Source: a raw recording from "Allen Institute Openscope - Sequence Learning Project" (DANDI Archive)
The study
Head-fixed mice passively watched three 2 s natural movie clips (A, B, C) while visual cortex was imaged, to ask whether neurons come to predict a learned sequence and whether several areas share this.

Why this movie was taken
It is one of many recordings made before, during and after sequence training; nobody chose it for what it shows. Awake male mouse 680787 (101 days, Cux2-CreERT2;Camk2a-tTA;Ai93), one earlier training session on record, 54 min into the session, after 500 A-B-C repeats, in the random-order part. Two-photon imaging of posteromedial visual cortex (PM), 263 µm deep; GCaMP6f in upper-layer excitatory neurons brightens when a cell fires. Left: fluorescence. Right: dF/F against each pixel's median in this clip, 0% black to +26% white; flickering speckle is noise. 1.21 µm per pixel; 142 frames over 59.26 s (about 0.42 s apart), each averaging 4 raw frames, smoothed, so fast events are blurred. Motion-corrected by the authors; no bleaching correction. Onsets (s): A 14.8, 36.8, 44.8, 54.8; B 2.8, 8.8, 10.8, 12.8, 16.8, 18.8, 20.8, 30.8, 32.8, 34.8, 38.8, 40.8, 50.8, 52.8; C 0.8, 6.8, 22.8, 42.8, 48.8, 58.8; grey -1.2, 4.8, 24.8, 26.8, 28.8, 46.8, 56.8. Running speed 0 throughout.

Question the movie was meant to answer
Which cells, if any, change in brightness, when, and does this relate to the clip or grey screen shown?

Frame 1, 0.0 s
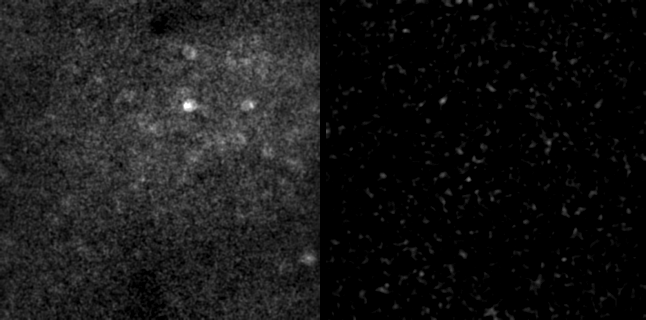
These are excitatory pyramidal neurons of PM, a higher visual area that receives input from V1 and other visual areas. When such a cell fires, calcium enters through voltage-gated channels and binds GCaMP6f, which brightens within tens to hundreds of milliseconds and dims over roughly a second as calcium is pumped out; isolated spikes may leave no visible trace here. In other work, layer 2/3 firing is sparse, with each movie clip driving only a small subset of cells. After 500 A-B-C repeats, the clips now come in random order, so a cell tuned to one clip should follow that clip wherever it falls, while a cell signalling expectation might care about what came before.

At this moment the mouse is still and has viewed grey for 1.2 s, with clip C due at 0.8 s. The population looks quiet: dF/F holds only scattered specks, with no soma-sized patch standing clearly above the noise. A few somata stand out in raw fluorescence, one strongly, but they have no matching dF/F rise, so their brightness is their usual level in this clip, probably reflecting higher indicator content or resting calcium rather than a burst now. Dark patches probably mark overlying blood vessels. Most neurons are dim, and silent cells may be invisible.

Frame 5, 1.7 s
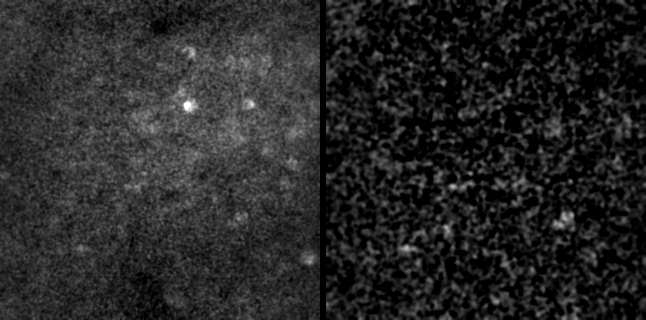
PM has probably begun responding to clip C, which came on at 0.8 s. The field stays quiet through onset, then dF/F rises weakly almost everywhere by 1.3 s. That spread suggests neuropil, the mesh of labelled dendrites and axons plus out-of-focus cells, taking up calcium as visual input arrives, though stray light from the screen could also lift the whole field.

By 1.7 s, a few soma-sized patches stand above this background. The clearest is a cell, or a close pair, in the lower part of the field that was indistinct during grey and is now visible in raw fluorescence; a second, weaker one lies further toward the opposite side. They probably fired several spikes, since local brightening at matching places in both views is hard to explain by stray light. The brightest resting soma shows no matching rise, so the response is selective. One presentation cannot separate tuning to C from a response to any clip after grey.

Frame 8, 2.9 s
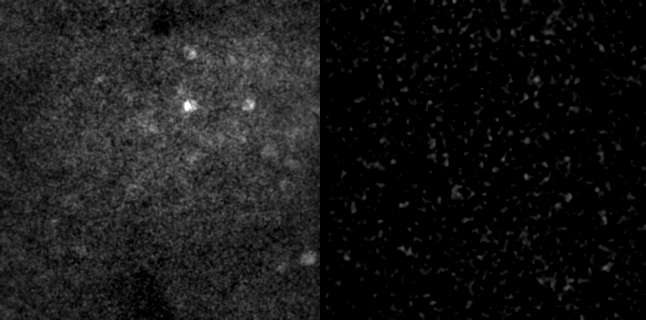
PM settles back to quiet rather than building a lasting response to clip C. The faint, field-wide rise persists at 2.1 s, weakens by 2.5 s while C is still showing, and by 2.9 s only scattered specks remain. Neuropil calcium could be clearing after an onset response, but the final drop is nearly uniform and falls close to the switch to clip B at 2.8 s, so a change in stray screen light remains possible.

The soma-sized patches are gone by 2.1 s. A small GCaMP6f transient could sink into noise that quickly, but I was too confident that they marked several spikes: several appeared together in one frame, so a brief shift of the tissue in depth could also explain them. The brightest soma shows only a crescent at 2.5 s, more like residual movement than firing. About 0.1 s into B, it is too early to judge a response to that clip.

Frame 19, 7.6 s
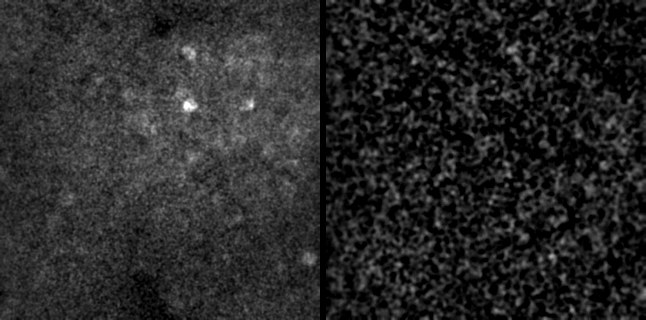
Single PM neurons now fire in brief, staggered bursts during clip B, as expected of sparse layer 2/3 coding. A small soma near the upper left edge, invisible at rest, begins to rise at 3.4 s and peaks strongly in both views 1.0 s into B (3.8 s), with a weaker soma nearby. By 4.6 s it has faded and a cell on the opposite side is up. At 5.0 s, 0.2 s into grey, a fourth soma brightens below the centre. Their different times argue against a depth shift, and each probably fired several spikes to some moment in B, though the fourth could be a response to B's end. A faint patch at 6.7 s, just before C, may be spontaneous.

The field-wide rise builds late in B, is gone by 5.9 s in grey, and returns from 7.1 s, 0.3 s into C, to be high at 7.6 s. This fits visually driven neuropil, but screen light varying with clip content could also contribute. No soma stands out as clearly as at 1.7 s, so those earlier patches gain no support as C-tuned cells.

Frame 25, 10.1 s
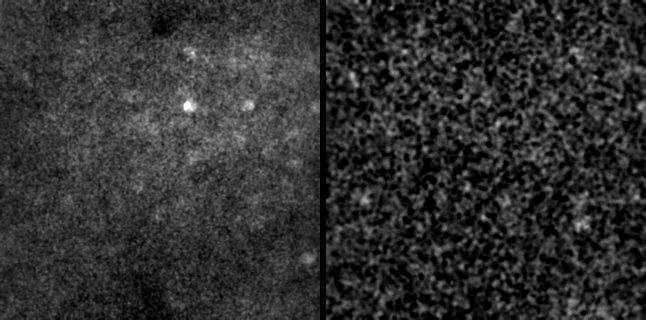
PM neurons keep firing one or a few at a time, first late in clip C and then partway into B. A cell some 55 µm below the brightest soma brightens in both views at 8.4 s, 1.6 s into C, with weaker patches elsewhere. Its residue dims through 8.8 and 9.2 s, the decay expected as GCaMP6f releases calcium after a short burst. No comparable burst was seen at this point in the first C, so its response to C is either unreliable or chance.

At 9.7 s, 0.9 s into B, the small soma near the upper left edge flares strongly and is almost gone by 10.1 s, when a weaker patch appears on the opposite side. It is the cell that peaked 1.0 s into the previous B, at the same place, so it may follow one scene in B. The other B burst does not repeat: the patch at 10.1 s is not where the opposite-side cell fired at 4.6 s.

The field-wide signal again dips around the C-to-B switch and recovers about 0.9 s into B. That repetition ties it to the clips. The dark vessels rise little more than a third as much as the brightest tissue, as expected of labelled neuropil, so evenly added screen light can be only a minor part.

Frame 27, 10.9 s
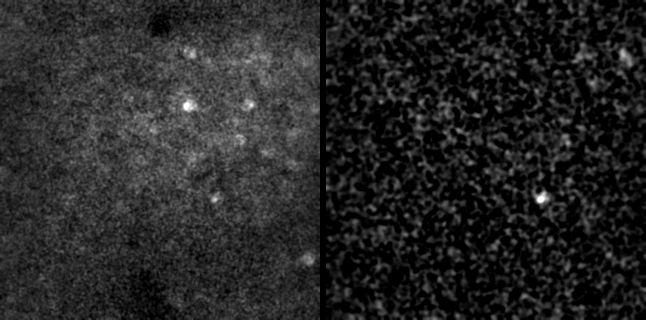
PM neurons keep handing activity from one cell to another as clip B ends and immediately repeats. At 10.5 s, 1.7 s into B, a soma in the upper right flares in both views, while a weaker ring-like pair appears on the opposite side. By 10.9 s the strong cell leaves only a faint residue, consistent with a brief burst followed by fast GCaMP6f decay, and a previously indistinct soma below the centre brightens strongly in both views. It is the cell that flared at 5.0 s, just after an earlier B gave way to grey. Since both rises fall 0.1 to 0.2 s after a B finishes, whatever comes next, the closing scene of B is a better explanation than the new B's start. The brightest resting soma still shows no matching rise.

A weak patch present at 10.1 s joins a thin streak running to the lower edge at 10.5 s, possibly an active dendrite.

The field-wide signal drops again by 10.9 s. Because B follows B, the drop does not require a change of clip. Fading neuropil calcium fits it, with screen light at most a minor contributor.

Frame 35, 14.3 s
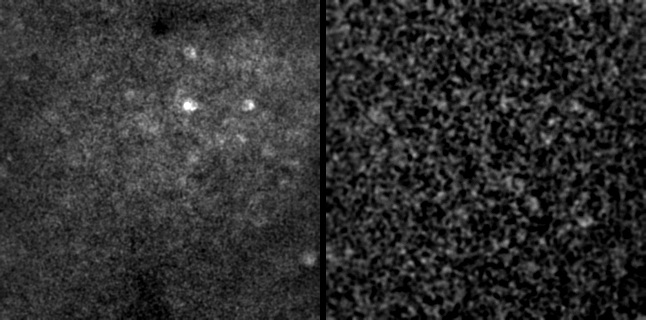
One PM neuron replays its response to clip B faithfully while its neighbours vary. The small soma near the upper left edge begins to brighten at 11.3 s and peaks at 11.8 s, 1.0 s into B, then rises again from 13.4 s to a peak at 13.9 s, 1.1 s into the next B. With its flares at 3.8 and 9.7 s, it has now fired about 1 s into all four showings of B and has stayed quiet in C and grey, which points to a scene near the middle of B rather than chance.

Other cells are less faithful. The soma below the centre decays to a faint residue by 11.3 s and does not fire at 13.0 s, just after the next B ends, so its link to B's close is unreliable. Weaker patches appear together at 12.6 s, one of them cut by the left border and still up at 13.0 s, and another border cell is bright at 13.4 s.

The field-wide signal is high at 14.3 s, 1.5 s into B, yet low at 12.2 and 12.6 s, 1.4 and 1.8 s into the previous B. Nearly matching clip times weaken screen light as the sole explanation and favour fluctuating neuropil activity, perhaps with arousal.

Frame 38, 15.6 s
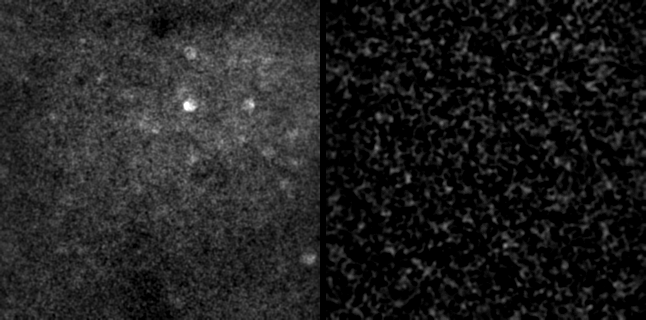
A single PM neuron fires late in clip B, and the first A then passes its opening 0.8 s without recruiting any clear cell. The active soma, in the lower right of the field, is faintly raised at 14.3 s, strongest in both views at 14.7 s, and lost in the noise by 15.1 s, as expected of a short burst with GCaMP6f decay. Its rise starts before A's onset at 14.8 s, so it cannot be a reaction to A arriving where training would have put C. It could be driven by late B or be spontaneous. The brightest resting soma still shows no matching rise.

The field-wide signal eases by 14.7 s, persists at 15.1 s and falls sharply by 15.6 s. This drop comes within A rather than at the switch, so clip changes alone do not explain these drops. Neuropil calcium may be falling as shared input wanes, but A's own changing screen light remains possible on this first showing.

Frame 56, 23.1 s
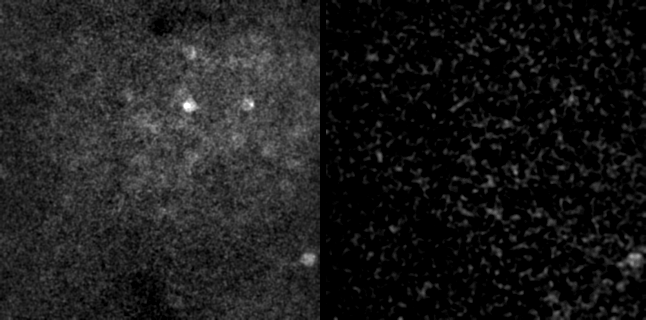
PM's most repeatable cell stays locked to clip B: the small soma near the upper left edge peaks at 17.7, 19.8 and 21.9 s, 0.9 to 1.1 s into each of three B showings. It has fired at that moment in all seven Bs so far, and in no A, C or grey, so irregular spontaneous bursting is now a poor explanation.

Other cells join only some showings. At 18.1 s a soma below and left of the brightest resting cell flares with another in the upper right; neither stands out at 19.3 s. The resting soma to the right of the brightest cell is raised at 18.9 s, almost at B's onset, falls back by 19.8 s, then saturates from 20.2 s (1.4 s into B) until 21.0 s and rises again at 22.3 s. It fires in a bout rather than at one scene. The soma below the centre flares at 21.0 s, just after a B ends, as at 5.0 and 10.9 s, though it missed several other B endings.

During the first A, two small somata rise weakly together at 16.0 to 16.4 s, close to noise. At 23.1 s, a resting soma at the lower right edge rises modestly, 0.3 s into C, too close to the switch to assign. The field-wide signal is then higher on the right than on the left, unlike uniform screen light.

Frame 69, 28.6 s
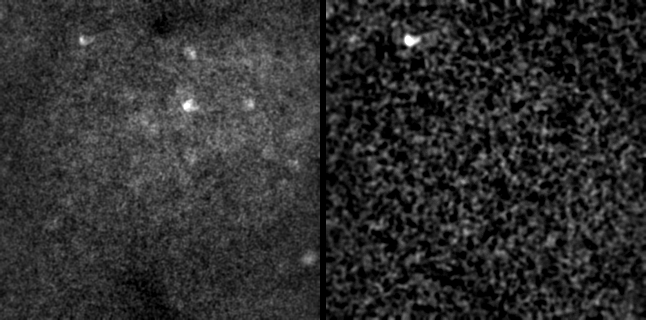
PM generates its own activity during this long grey stretch, so not every burst here is a reply to a clip. First, still in C, the brightest resting soma brightens for a single frame at 23.5 s, 0.7 s into the clip: a ring of about 15% dF/F, its first clear rise, probably a brief burst. The lower-right resting soma's rise is gone by 24.0 s, and a field-wide rise at 24.8 s, as C ends, has faded by 25.6 s. At 28.6 s, 3.8 s into unchanging grey, a soma left of the upper vessel, indistinct at 28.2 s, flares strongly in both views, probably a spontaneous burst.

A patch near the upper left border brightens at 26.9 and 27.3 s. It lies about 45 µm from the soma that fires in B, so it is another cell, also spontaneously active, and the B cell itself stays quiet through grey.

The field-wide signal surges at 28.6 s. Screen light cannot explain this surge; spontaneous neuropil activity, perhaps with arousal, can. The dark vessels again rise only about a third as much as the brightest tissue, as they do during clips. The resting cells have not shifted sideways, so the flaring cell's short extension may be part of the cell rather than smear.

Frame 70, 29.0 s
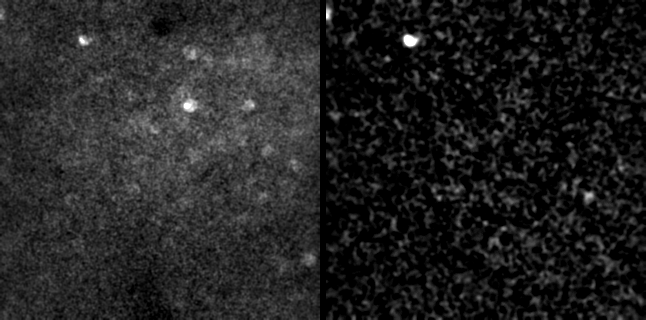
The spontaneous burst outlasts the population surge around it. The soma left of the upper vessel is still strongly bright in both views, 4.2 s into unchanging grey, while the field-wide signal has halved in 0.4 s. The neuron therefore probably kept firing or is still holding calcium from its burst; dF/F is clipped at 26%, so I cannot tell whether it is still rising. A short lobe remains on one side of it although the brightest resting soma is round, so the lobe is more likely a process or an adjoining part of the cell than smear.

The field-wide drop needs no screen change, since grey simply continues. Shared neuropil input is probably waning; the resting cells hold their positions to within about 1 µm, so sideways settling of the tissue is an unlikely cause.

Two other patches appear: one cut off by the upper left border, already faint at 28.6 s, and a weaker one over a faint soma in the lower right. Both may be spontaneous firing, though only a local depth shift could otherwise bring them up.

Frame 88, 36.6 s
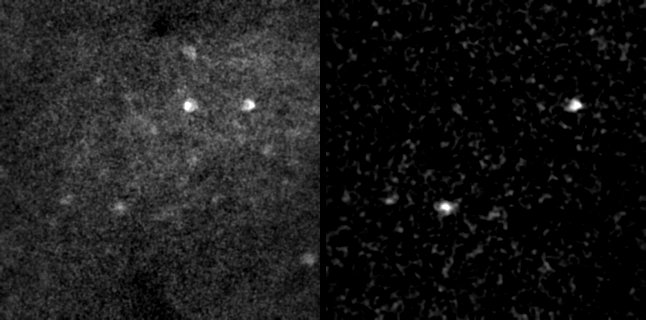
PM returns to clip B with one faithful cell, one cell firing in bouts and several one-off bursts. The spontaneous grey burst left of the upper vessel fades at 29.4 s and is gone by 29.8 s. A lower-left soma rises at 30.3 s, still in grey, and by 31.1 s, 0.3 s into B, a compact soma beside the lower vessel flares with another in the lower right.

Over three consecutive Bs the small upper-left soma peaks at 31.9 and 34.0 s, 1.1 and 1.2 s into B, and rises only weakly at 35.3 s. Its timing holds while its amplitude falls; in mouse V1, natural-movie responses likewise keep their timing better than their size (PMC8397750). The resting soma right of the brightest cell rises at 33.6 and 34.0 s, then saturates from 35.7 s, 0.9 s into the last B, and is still bright at 36.6 s. Its onsets are scattered, so it is not tied to late B.

The soma below the centre rises around B endings again, modestly at 32.8 s and strongly at 34.9 s, and is gone by 35.7 s. A lower-left cell is bright from 35.7 to 36.6 s. A has not started, so none of these cells is responding to it. The field-wide signal is high at 34.0 s and low at 36.6 s.

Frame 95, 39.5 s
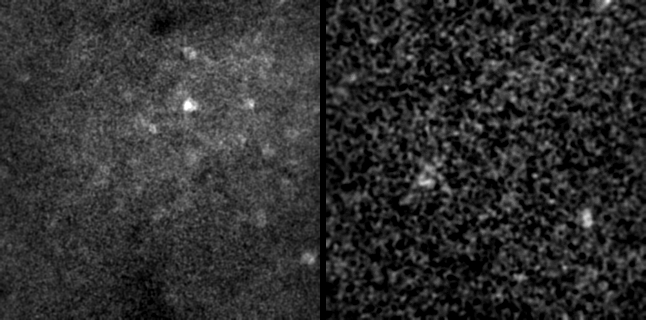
PM lets its late-B activity decay as clip A arrives, and A recruits only weak activity. The resting soma right of the brightest cell is still strong at 37.0 s, 0.2 s into A, weaker at 37.4 s and lost in noise by 37.8 s; the lower-left soma is already faint at 37.0 s. Both follow the expected GCaMP6f decay of bursts begun in B. The soma below the centre rises modestly at 37.0 s, once more just after a B ends, this time with A next. A cell cut by the right border rises at 37.4 s, where it had flared strongly at 34.0 to 34.5 s. At 38.2 s, 1.4 s into A, the two small somata that rose weakly late in the first A rise weakly again, a tentative hint of an A response.

The small upper-left soma stays quiet in A, then brightens in both views at 39.1 s, 0.3 s into B, earlier than its usual moment, and dims at 39.5 s.

The field-wide signal falls early in A, as on the first showing, so the clip may shape it through neuropil. It surges at 39.5 s along with patches at lower left, lower right and the top border, without any sideways shift of the resting cells.

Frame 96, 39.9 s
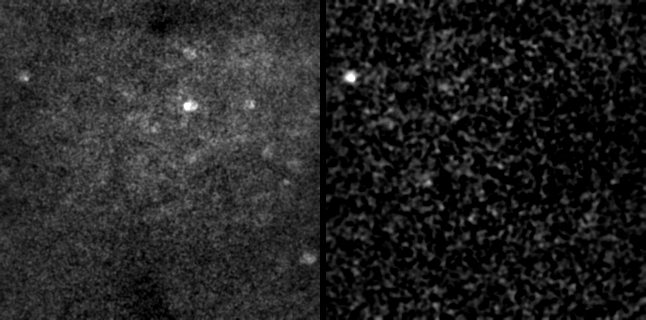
The small soma near the upper left edge fires strongly again within this same showing of B. After a rise at 39.1 s and a dip at 39.5 s, it stands out 1.1 s into B as a compact spot in both views, so new spikes probably loaded it with calcium again. No other soma rises comparably, which argues against a depth shift. The moment is its usual one: in nine of the ten earlier Bs it peaked 0.9 to 1.2 s after onset, and in the tenth it rose only weakly and earlier. A neuron driven by one scene near the middle of B explains this better than irregular spontaneous bursting; the early rise at 39.1 s is the exception.

The lower-left patch has shrunk to a trace and those at lower right and the top border are lost, probably as calcium clears. The field-wide signal also falls, more on the right. It was high at 34.0 s, almost this far into an earlier B, so clip light alone is a poor explanation; fluctuating neuropil fits better.

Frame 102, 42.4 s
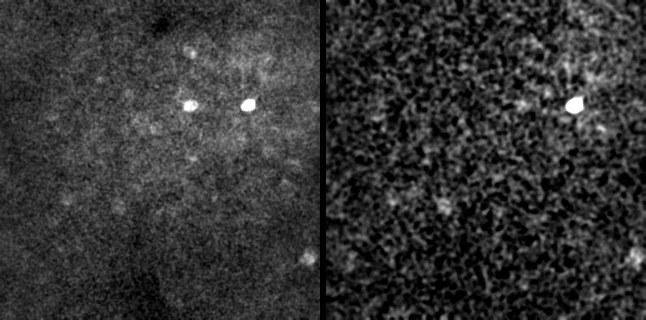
The resting soma right of the brightest cell fires its strongest burst so far during clip B. It begins rising at 42.0 s, 1.2 s into B, and by 42.4 s saturates dF/F and rivals the brightest soma in raw fluorescence, so many spikes probably loaded it within a few hundred milliseconds. Earlier strong rises began 1.4 s (20.2 s) and 0.9 s (35.7 s) into B, with B and A to follow; C comes next this time, so expectation of one particular clip is a poor explanation. The onsets are loose, and it ignored the B just before this one, so any drive from B is unreliable.

The small upper-left soma, by contrast, stays close to noise in this B, its first miss after eleven showings with a rise. The soma below the centre brightens at 40.8 and 41.2 s, as one B ends and the next begins, and is gone by 41.6 s; it has now risen after seven B endings, whether grey, A or another B followed, but skipped others. The lower-right resting soma rises modestly at 41.2 s.

The field-wide signal surges at 42.4 s, strongest near the bursting cell's side, yet was weak at a similar point in the previous B, favouring variable neuropil over clip light alone.

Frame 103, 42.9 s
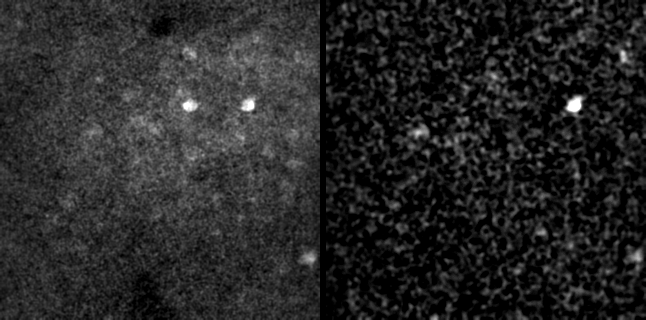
The neuron right of the brightest resting cell has passed the peak of its burst and is probably clearing calcium as clip B gives way to C. Its soma is dimmer and more compact in raw fluorescence. It still saturates dF/F, so its true rate of decay is hidden, and further spikes are possible. C began only 0.1 s ago, so this is a carry-over from B, not a reply to C.

The field-wide signal falls sharply around it, most on the right where it had surged. The soma therefore holds its own calcium load above a fading neuropil, although the drop coincides with the clip switch and screen light could contribute a little.

A soma in the left half and another near the upper right edge rise modestly in both views, too close to the switch to credit to C. The lower-right resting soma is raised, as at 41.2 s and, after a lull at 42.0 s, again at 42.4 s. Because the renewed rise began in B, C onset cannot have started it, which weakens a C reading of its similar rise at 23.1 s.

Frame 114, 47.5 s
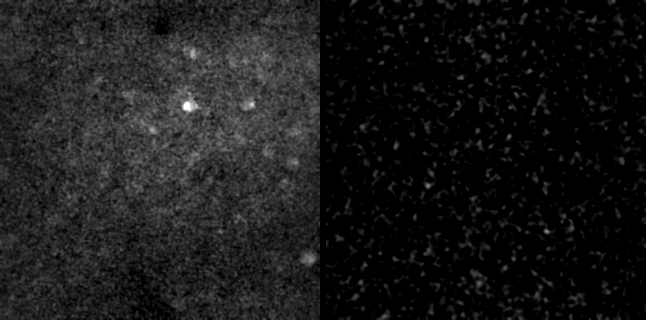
PM goes from a few strongly active cells in clip C to brief firing late in A and then quiet in grey. The neuron right of the brightest resting cell stays saturated in dF/F from 42.4 to 45.0 s with no steady decline, so it probably kept firing through C rather than merely clearing one load. It is weak at 45.4 s, lost at 45.8 s and up again at 46.2 s, 1.4 s into A.

A lower-left soma rises at 43.3 s, 0.5 s into C, peaks at 43.7 s while the field-wide signal is low, stays bright at 44.1 s and leaves only a residue at 44.6 s. No soma stood out there in the C that began at 6.8 s, so a response to C is unreliable or chance. The lower-right resting soma peaks at 43.3 s, so C may have added spikes to a rise begun in B.

In A, a right-side soma rises at 45.8 s. At 46.2 s two small somata, one below the brightest soma and one above it near the top, rise together, the lower one strongly. Both also rose weakly late in the two earlier As, so they are tentative A-responsive cells. The upper-left B cell rises weakly at 46.7 and 47.1 s, its first rise clearly outside B. The field-wide signal climbs late in A, then falls by 47.5 s in grey.

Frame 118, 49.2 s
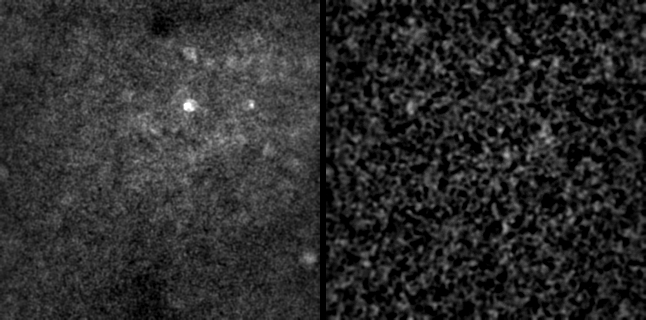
PM stays nearly silent at the level of single cells through the end of grey, while its shared background signal fluctuates. The field-wide signal climbs from its low at 47.5 s to 48.3 s, 1.5 s into unchanging grey, then eases by 48.8 s. Screen light cannot explain that rise, so it probably reflects spontaneous neuropil activity; the resting cells keep their positions, so sideways tissue movement is unlikely.

At 48.8 s a small patch near the upper left border brightens weakly, then is lost by 49.2 s. It lies where a patch rose in grey at 26.9 s, about 45 µm from the soma linked to B, so it says nothing against that cell's tuning. It is too early to be a reply to C and is probably spontaneous.

By 49.2 s, 0.4 s into C, the field-wide signal is higher again, strongest in a diffuse area right of centre, as expected of visually driven neuropil. A similar early rise followed grey in the first C. No soma stands out clearly yet.

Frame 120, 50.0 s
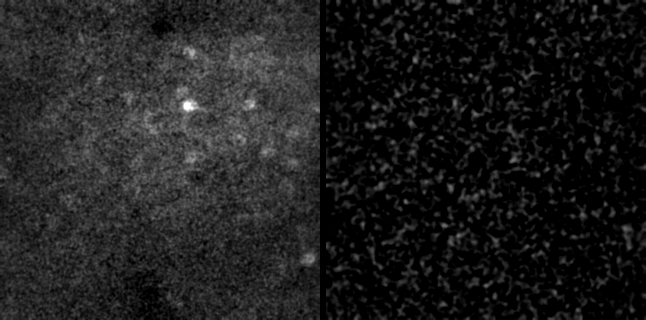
PM's shared signal falls midway through clip C, with almost no cell firing clearly. The field-wide dF/F eases at 49.6 s and drops to about a third of its 49.2 s level by 50.0 s, 1.2 s into C, with no clip switch. In the first C, also shown after grey, it persisted at about this clip time. The same scene therefore does not fix the signal's level, so clip light alone explains it poorly; neuropil input is probably waning, perhaps with arousal.

Several somata stand out better in raw fluorescence at 50.0 s, including the one right of the brightest cell, but none has a matching dF/F rise. They are probably resting cells seen against a dimmer neuropil, or slightly better in focus, rather than newly active.

The only distinct rise is a patch cut by the left border at 49.6 s, lost by 50.0 s. A cell at the same place rose at 12.6 and 13.0 s in B, so this is probably a short burst of a real cell with no fixed preference. No clear C-responsive cell emerges here.

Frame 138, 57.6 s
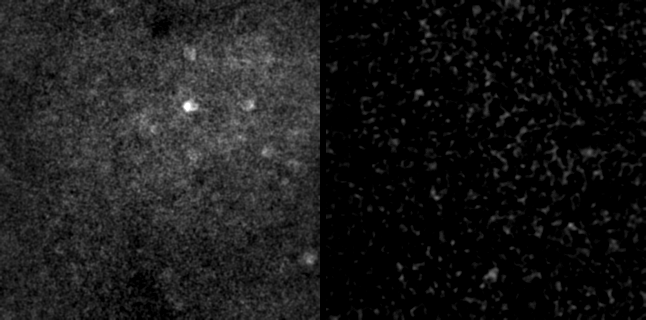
PM passes through two more showings of clip B and one of A almost without somatic bursts, then fires spontaneously in grey. The small upper-left soma shows no clear rise in either B, only a trace near noise at 53.8 s, and with the showing at 40.8 s it has now skipped the last three. The neuron right of the brightest cell and the soma below the centre are silent too. Adaptation or lower arousal could quiet all three, although small responses may simply be invisible: in this mouse line most two-spike events are missed at this kind of field size (PMC8060029).

At 55.9 s, 1.1 s into A, the tentative A pair rises again, so weakly that it barely clears the noise. At 53.8 s a diffuse, elongated rise appears near the brightest soma without a distinct new cell in raw fluorescence, so it is probably local neuropil. At 57.2 s, 0.4 s into grey, three well-separated somata brighten together and are almost gone by 57.6 s, either spontaneously or after A's end. A lower-field soma is weakly up at 57.6 s.

The field-wide signal dips at 52.1 s, recovers briefly at 53.4 s, sinks again by 55.5 s and rises at 57.2 s in grey, when a constant screen cannot drive it. What remains at 57.6 s is stronger on the right.

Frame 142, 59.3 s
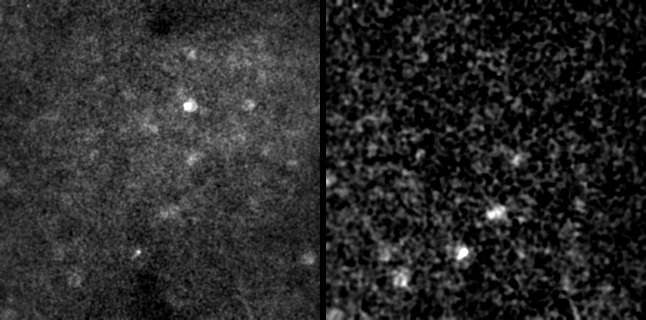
PM leaves the closing grey with spontaneous firing, then becomes broadly more active as clip C begins. The lower-field soma raised at 57.6 s is lost by 58.0 s. A lower-left soma is faintly up at 58.4 s, clear in both views at 58.8 s and still bright at 59.3 s, so its rise began in grey and C cannot have started it. A compact soma beside the lower vessel then flares at 59.3 s. The same two cells fired in the same order at 30.3 and 31.1 s, also as grey gave way to a clip, B that time; they may prefer the end of grey or drive one another, but two examples cannot show this.

A soma or close pair below the centre is faint at 58.8 s, right around C's onset, and bright in both views 0.5 s into C. It lies about 85 µm from the paired patch in the first C, so it is a different cell, and it was also raised around 33 to 35 s in B. It gives no support for a C response.

The field-wide signal rises at the same time, as expected of visually driven neuropil, along with a thin streak at the lower edge, perhaps a dendrite. The resting cells have not shifted, so these are probably real calcium rises, but the movie ends before any decay could show bursts.

